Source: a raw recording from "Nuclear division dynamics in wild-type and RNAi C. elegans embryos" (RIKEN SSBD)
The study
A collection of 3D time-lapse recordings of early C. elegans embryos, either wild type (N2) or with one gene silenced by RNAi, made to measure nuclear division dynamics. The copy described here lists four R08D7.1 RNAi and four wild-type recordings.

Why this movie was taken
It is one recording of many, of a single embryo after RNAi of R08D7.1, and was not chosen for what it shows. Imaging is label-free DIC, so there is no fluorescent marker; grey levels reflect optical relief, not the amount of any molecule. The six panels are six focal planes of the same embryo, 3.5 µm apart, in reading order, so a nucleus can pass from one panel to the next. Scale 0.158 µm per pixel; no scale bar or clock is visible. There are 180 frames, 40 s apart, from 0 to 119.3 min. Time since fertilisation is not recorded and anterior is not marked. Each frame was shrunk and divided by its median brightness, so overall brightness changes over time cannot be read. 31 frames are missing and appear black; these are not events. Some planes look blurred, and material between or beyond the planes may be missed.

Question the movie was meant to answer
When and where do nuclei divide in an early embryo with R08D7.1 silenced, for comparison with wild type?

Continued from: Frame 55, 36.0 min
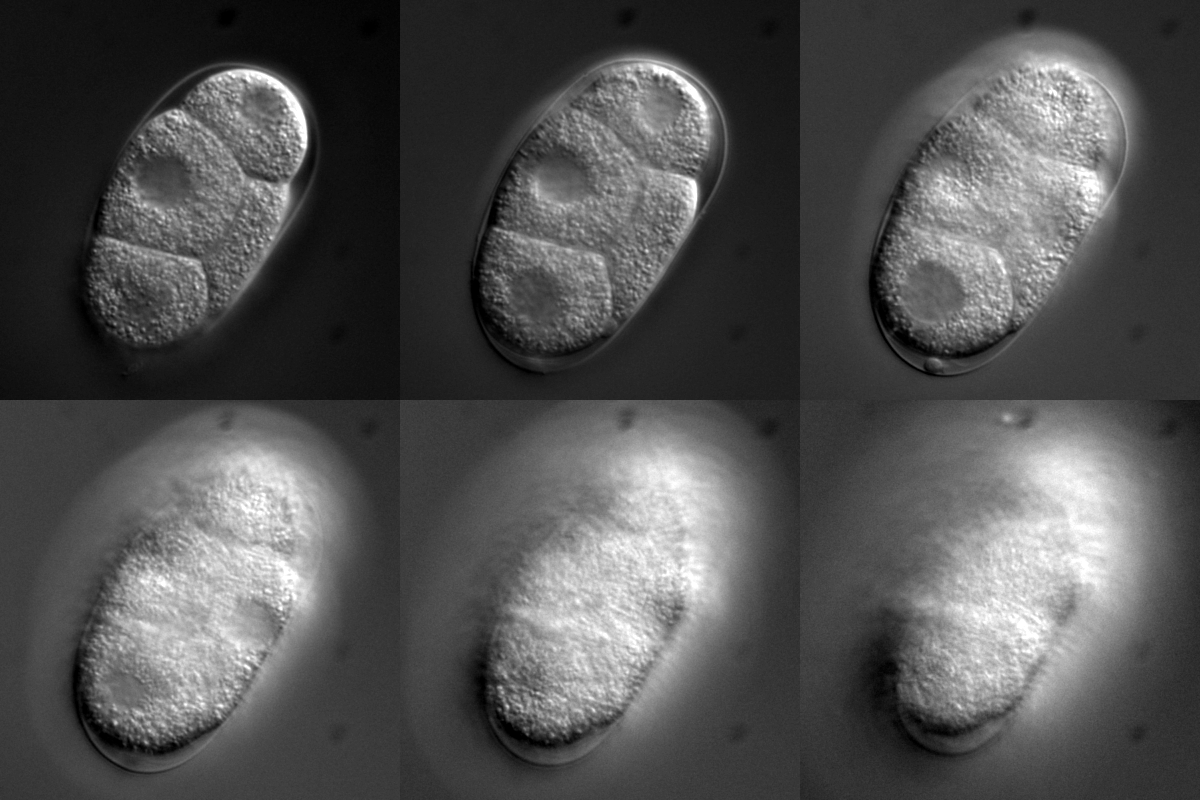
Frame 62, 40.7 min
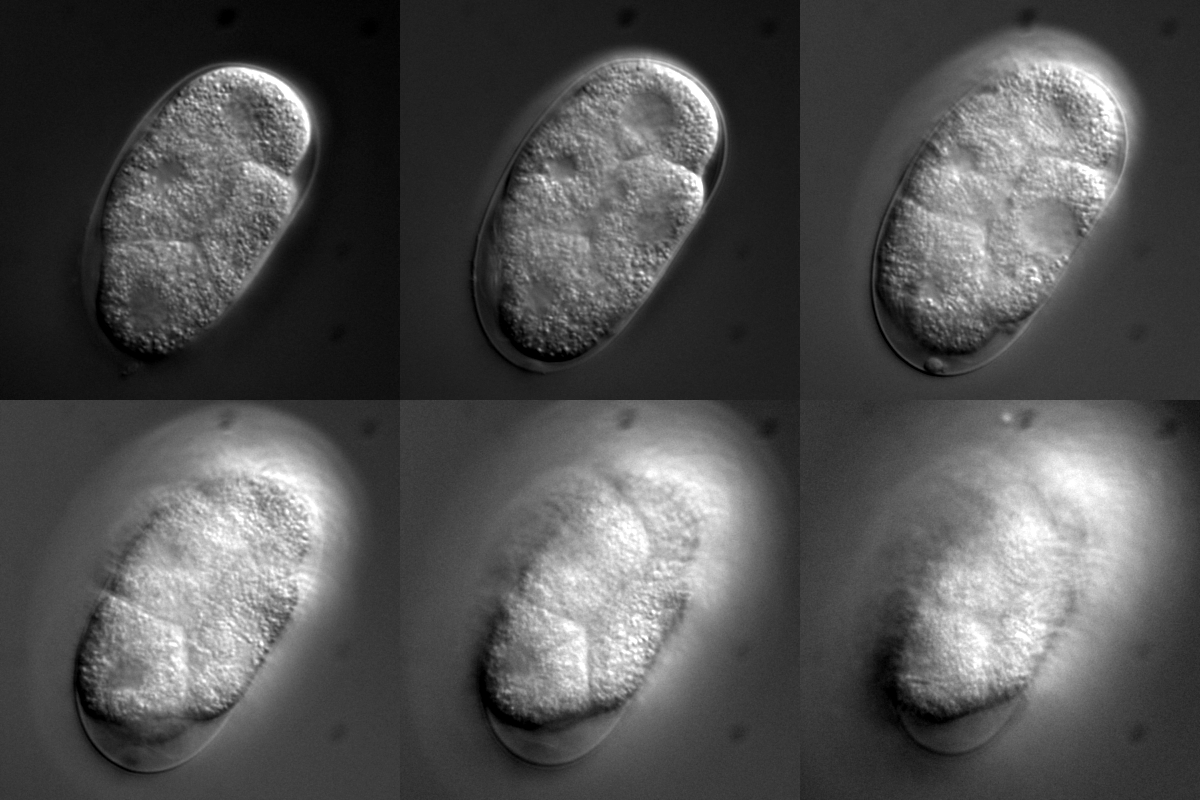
ABa and ABp are dividing while EMS and P2 remain in interphase, so the four-cell embryo keeps the expected AB-before-P1-lineage order. The two AB nuclei are distinct at 37.3 min, lose their sharp outlines by 38.7-39.3 min, and leave only small clearings by 40.0-40.7 min. This fits envelope breakdown followed by spindle assembly; EMS and P2 keep large smooth nuclei.

Between 39.3 and 40.7 min, rounded cell surfaces emerge sharply in the deeper planes where ABa and ABp had been indistinct. Both cells are probably elongating through the depth of the egg in anaphase, roughly along the left-right axis, as in wild type. A furrow between daughters would then lie nearly parallel to the planes, and completed cytokinesis is not evident.

The same push probably displaces EMS, whose nucleus jumps from the fourth plane to the second and third by 40.7 min. This reversal weakens my earlier idea of steady rolling. The cell mass also pulls farther from the anterior shell.

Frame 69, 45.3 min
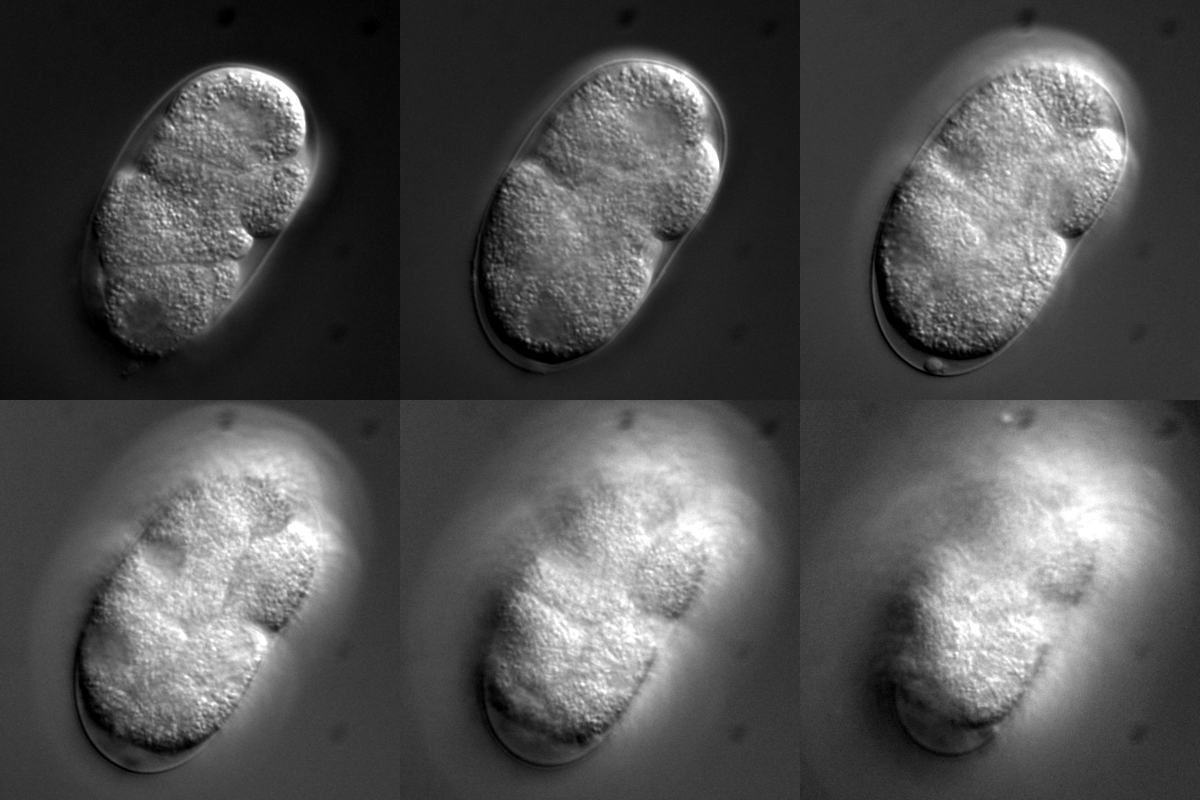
EMS now divides along the anterior-posterior axis ahead of P2, continuing the expected order AB daughters, EMS, P2. The EMS nucleus is still visible at 41.3 min, faint at 42.0 and gone by 42.7, consistent with envelope breakdown. A notch enters EMS's ventral flank by 44.0 min and is a deep cleft by 45.3, rounding off a posterior lobe beside P2. This is probably E, with MS anterior to it, though I cannot confirm a complete membrane. In wild type, Wnt and SRC-1 signals from P2 orient this spindle and specify E; the axis seen here fits, but fate is not visible.

P2 keeps a distinct nucleus to 44.0 min, then its outline blurs, perhaps at mitotic entry.

A nuclear disc in the anterior cell by 42.0-42.7 min suggests the AB daughters have finished mitosis, though overlap hides some of the four expected cells. Their boundaries shift markedly, and the anterior gap narrows in the deeper planes, probably as EMS elongation pushes its neighbours forward.

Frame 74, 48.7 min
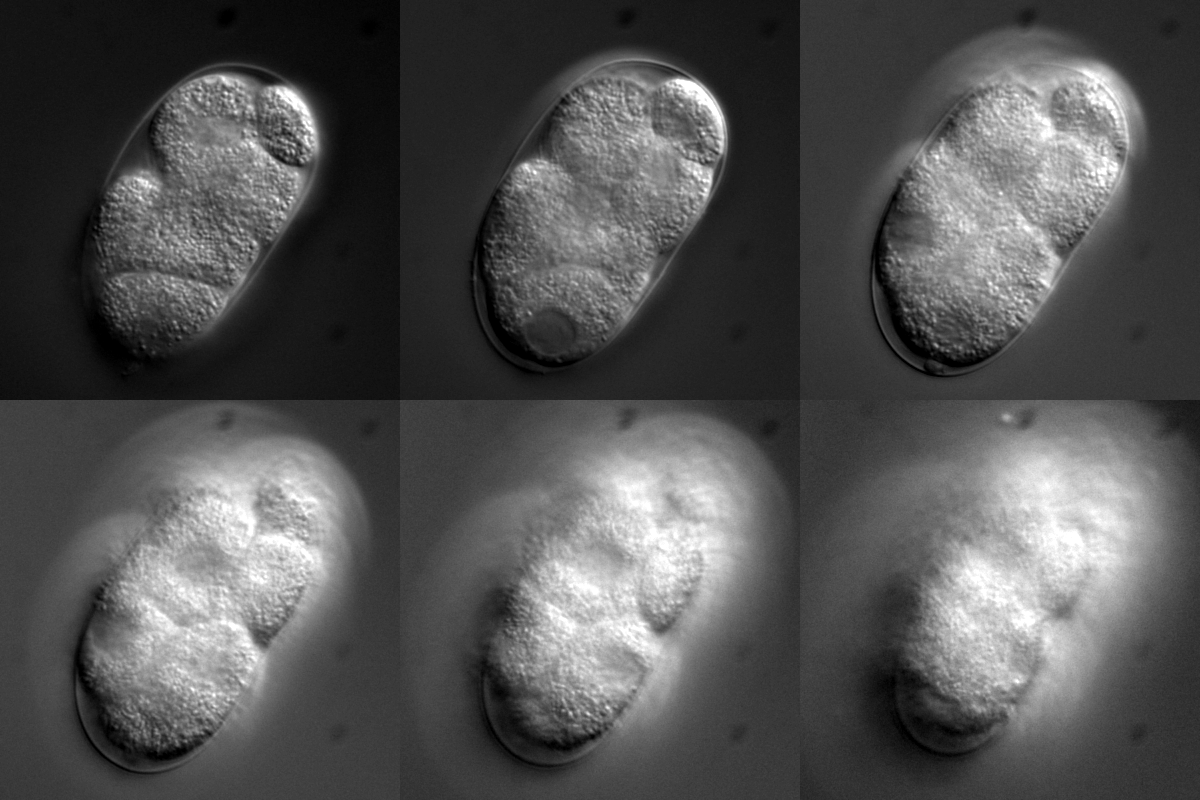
P2 has now divided, probably completing the move to the eight-cell stage, although I cannot count all eight cells through the overlap. P2's ventral-posterior surface flattens and dips at 46.7 min, a furrow is clear by 47.3, and by 48.0-48.7 a small rounded cell is separate from a larger dorsal one. This unequal cut identifies P3 and C. Its furrow trails EMS's by about 3 min, keeping the wild-type order.

P3 forms on the ventral side against E. In wild type, P2 reverses its polarity, placing the germline daughter beside the gut founder; the position fits, but polarity proteins are not visible. A smooth clearing in P3 by 48.0 min is probably its nucleus re-forming, while C's is fainter.

E has a nuclear disc by 46.0-46.7 min, confirming that EMS completed mitosis. The superficial cleft on its anterior side closes as contacts spread. A sharply outlined nucleus in an anterior AB granddaughter shows that this cell is in interphase.

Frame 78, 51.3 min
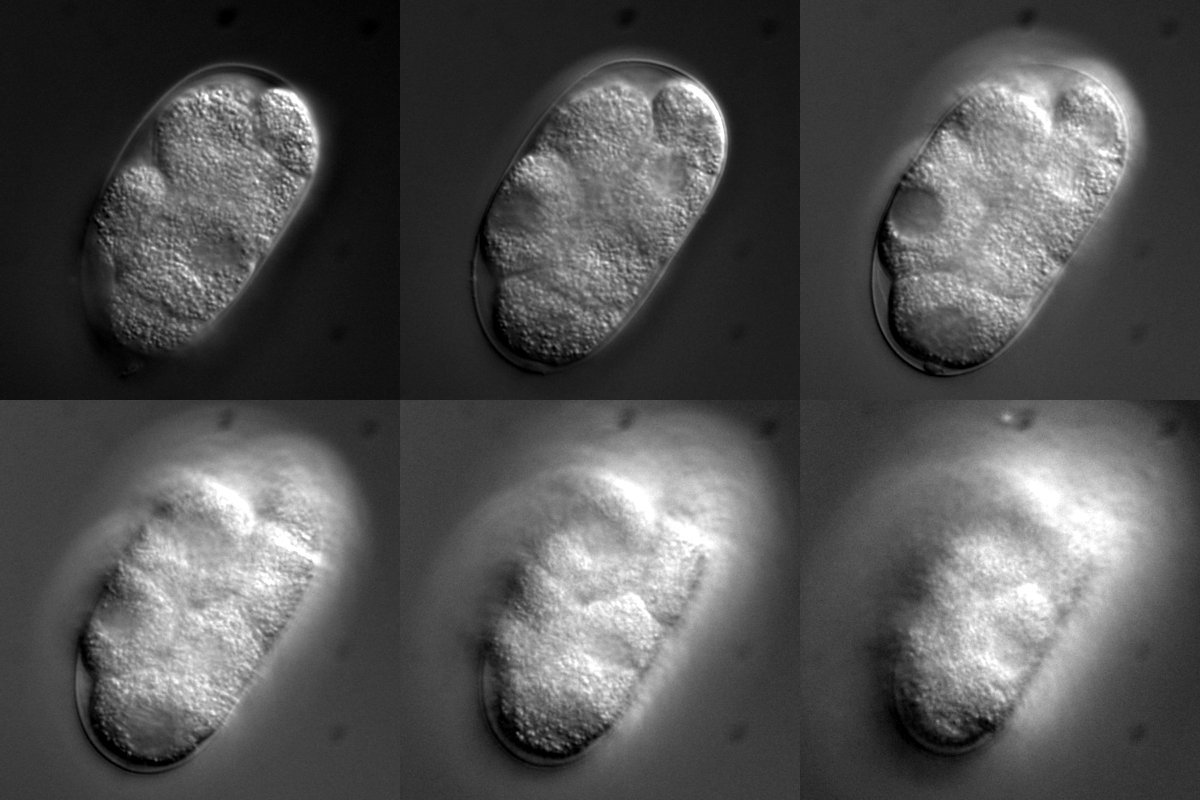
The embryo is rearranging its cells within the shell between divisions, with no new furrow identified. An anterior AB granddaughter moves deeper: its nucleus goes from the second plane at 48.7 min to the third by 50.7, reaching the fourth at 51.3, and its boundary with the cells behind deepens too, so this is more than nuclear migration. A clearing, probably another nucleus, meanwhile emerges in the first plane near the ventral flank. It is probably in another AB granddaughter, since a separate nucleus deep on the ventral side, between E and the anterior cell, suits MS better. Partial rolling of the cell mass or cells sliding past each other could explain these shifts; neither can be excluded.

The cleft on the ventral flank largely smooths out, through spreading contacts or the turn itself, while a dorsal notch opens behind the anterior cell.

A cell on the dorsal flank, probably an ABp daughter, shows a large, sharp nucleus by 50.7 min, so it remains in interphase. The anterior nucleus looks broader and softer-edged at 51.3 min while it lies between two planes, so this is not good evidence of mitosis. The AB granddaughters should normally divide next, roughly together.

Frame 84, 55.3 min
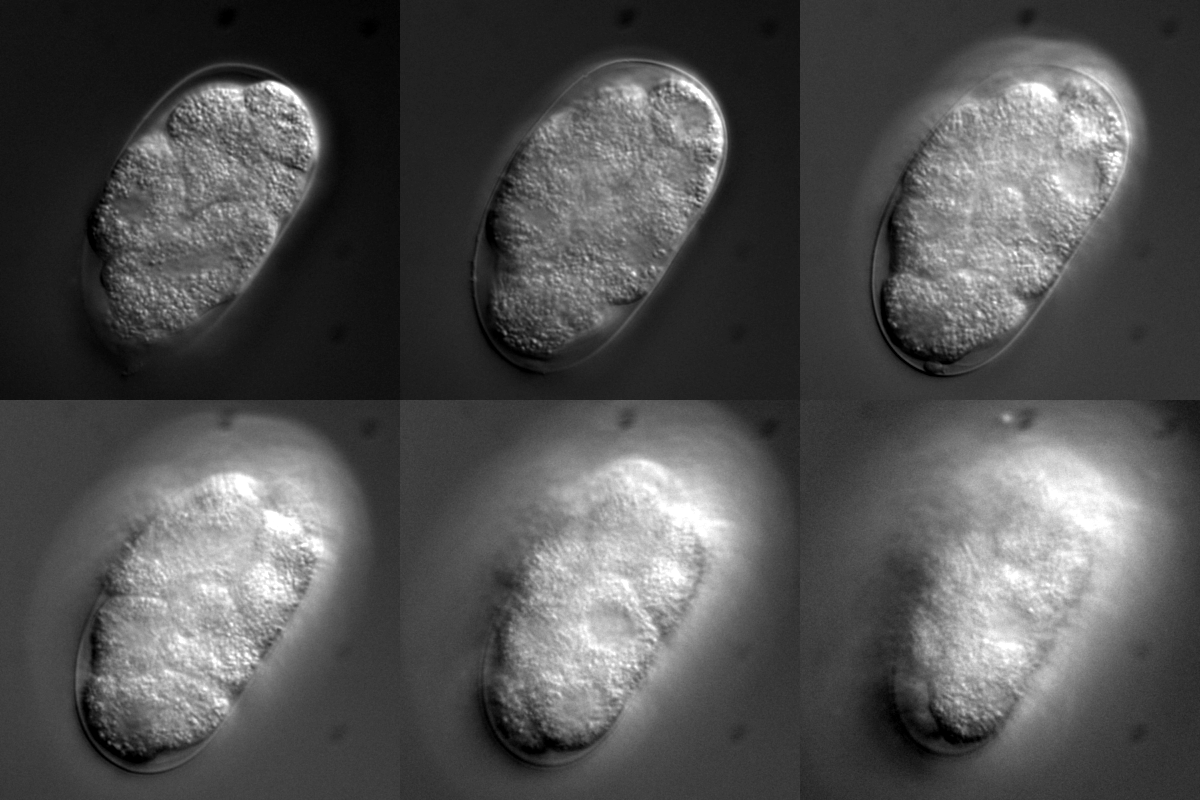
The AB granddaughters enter mitosis nearly together. The anterior nucleus is still round and sharp in the fourth plane at 52.0 min, so its earlier softness was defocus; by 53.3 min it has lost its outline and left an elongated clearing. The large dorsal nucleus shrinks to an ill-defined clearing by 54.0 and is lost by 55.3, consistent with envelope breakdown. The first-plane nucleus fades over the same minutes and leaves a long streak across the egg by 54.7-55.3, probably a spindle region with the cell elongating in anaphase. Its timing supports an AB granddaughter.

P3 and the cell beside it, probably E, keep distinct nuclei at 55.3 min, as does a deeper ventral cell, probably MS. Lineage-specific cell-cycle timing therefore persists.

The dorsal notches shallow and new boundaries sharpen in the first plane, as dividing cells push their neighbours. An anterior indentation in the deepest planes may be an early furrow; completed cytokinesis is not evident.

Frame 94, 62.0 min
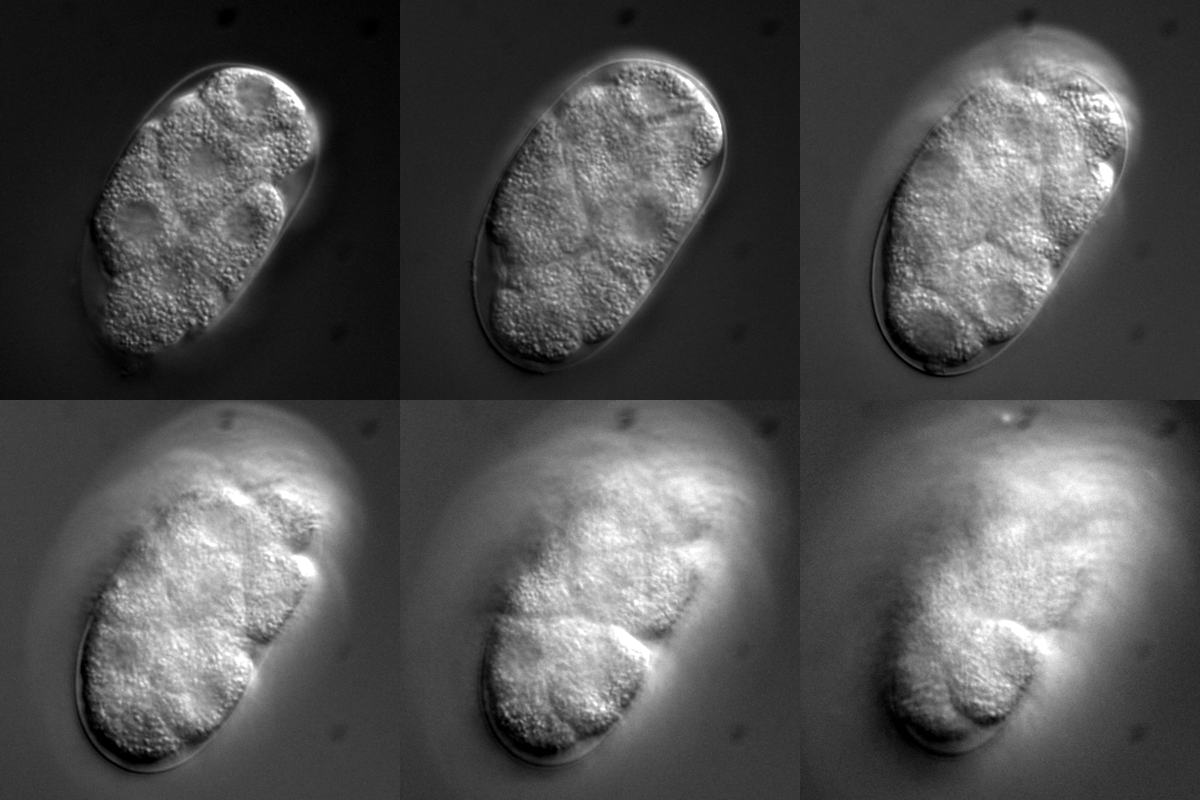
The AB granddaughters have divided, and the later lineages are following. The anterior AB cell splits into rounded lobes by 56.7 min, making the indentation at 55.3 min probably an early furrow. Nuclei reappear on the dorsal flank from about 56.7 min; four in the first plane and two anterior ones in the third are clear by 62.0 min. Overlap prevents a count of all eight expected AB descendants.

The deep ventral cell, probably MS, keeps its nucleus to 57.3 min and loses it by 58.7, fitting mitotic entry. E follows: its disc is distinct at 58.7 min, diffuse at 60.6 and gone by 62.0, when a ventral notch cuts in where it lay. This is probably E's furrow, though a neighbour's boundary is possible. The order AB, MS, E matches wild type. A nucleus at the posterior tip is probably P3's, still in interphase.

A deep cleft opens behind the anterior cells between 60.6 and 62.0 min, probably as dividing neighbours round up and strain their contacts.

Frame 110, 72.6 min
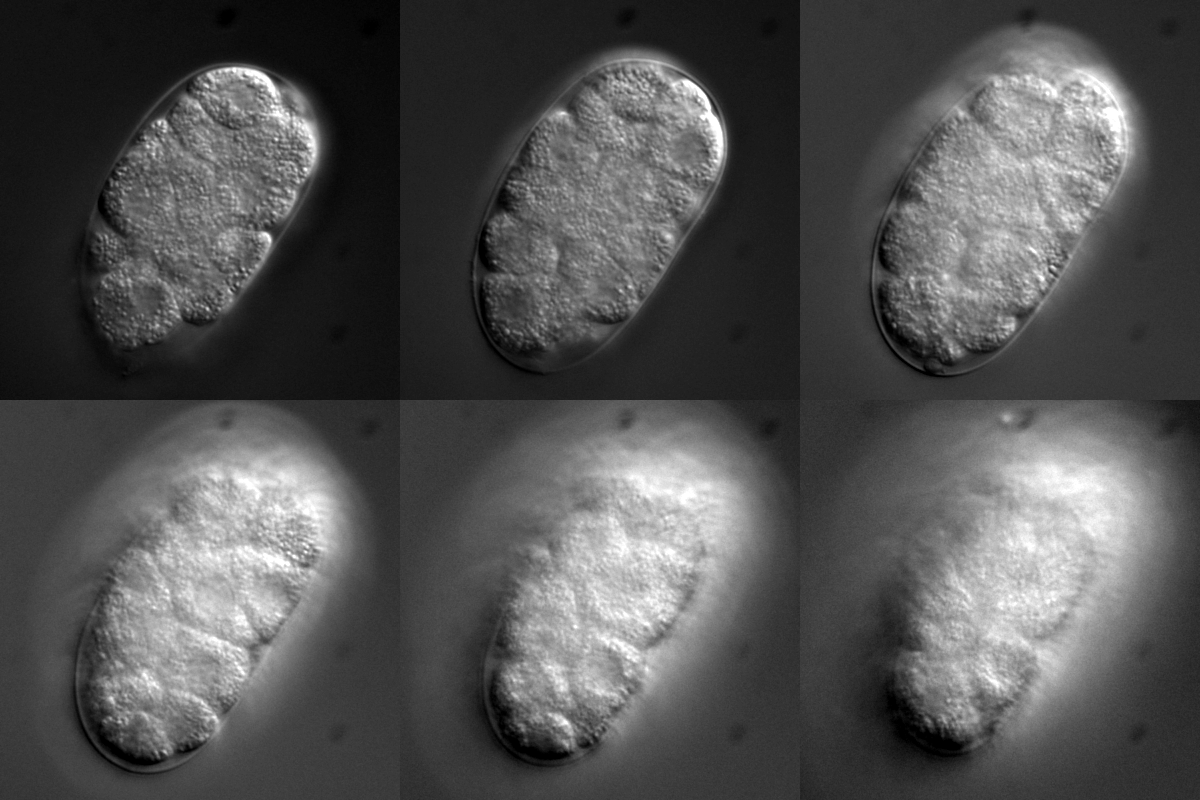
The AB descendants spend most of this interval in interphase, then enter their next mitosis nearly together. In the first plane, their nuclei stay distinct to 69.3 min, blur by 70.6 and are gone from the central cells by 72.6, while two anterior nuclei deeper in the embryo disappear over the same minutes. Smaller rounded lobes then crowd the anterior end and flanks, so some cells have probably divided, though overlap prevents a count. About 16-17 min separates this breakdown from the last, slightly longer than the previous AB cycle.

The cleft behind the anterior cells closes into a straight contact by 67.3 min. The ventral notch persists, and a nucleus beside it by 65.3 min supports E's furrow, though an MS daughter is possible. A large posterior cell loses its first-plane nucleus by 64.7 min, perhaps C entering mitosis after E, but no furrow can be followed.

At the posterior tip, the nucleus taken as P3's remains in place and enlarges, becomes a broad, lens-shaped clearing by 70.6 min and a streaked zone by 72.0. By 72.6 a small clear cell stands apart on its ventral side. This is probably P3 dividing into P4 and D, alongside the AB wave, although those fates are not visible.

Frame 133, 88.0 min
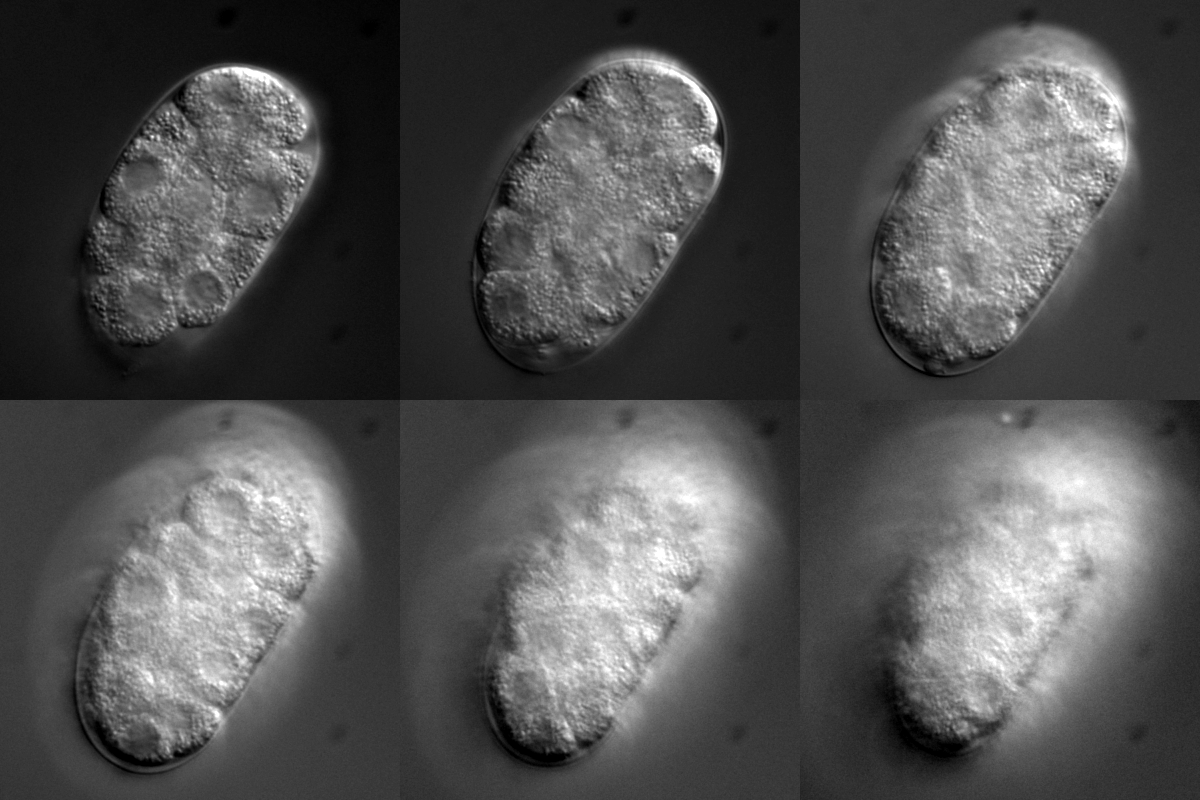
The AB descendants complete the division begun by 72.6 min and spend most of this interval in interphase, now as smaller, more numerous cells. Nuclei reappear in the first plane by 74.6-75.3 min and are sharply bounded by 78-80 min. By 85.3 min several nearly fill the clear centres of their cells, as expected if nuclear import continues while cell volume halves at each cleavage.

At 88.0 min the central first-plane nucleus has blurred and the posterior one is a broad, ill-defined clearing, while nuclei on the flanks and toward the anterior stay distinct. Some cells may therefore be entering mitosis, though displacement between planes is possible.

On the ventral-posterior flank, a cell with a large, sharp nucleus at 80.0 min divides out of step with the AB cells: its outline fades by 80.6, a clear zone stretches along the flank by 82.0, and a cleft separates two cells by 83.3 min, with a nuclear disc soon visible in one. The timing suggests a cell outside the AB lineage, but its identity is open. Gastrulation begins in wild type at the 26-cell stage with Ea and Ep moving inward (PMC3583717), but no ingressing cell can be identified here. No division failure is evident.

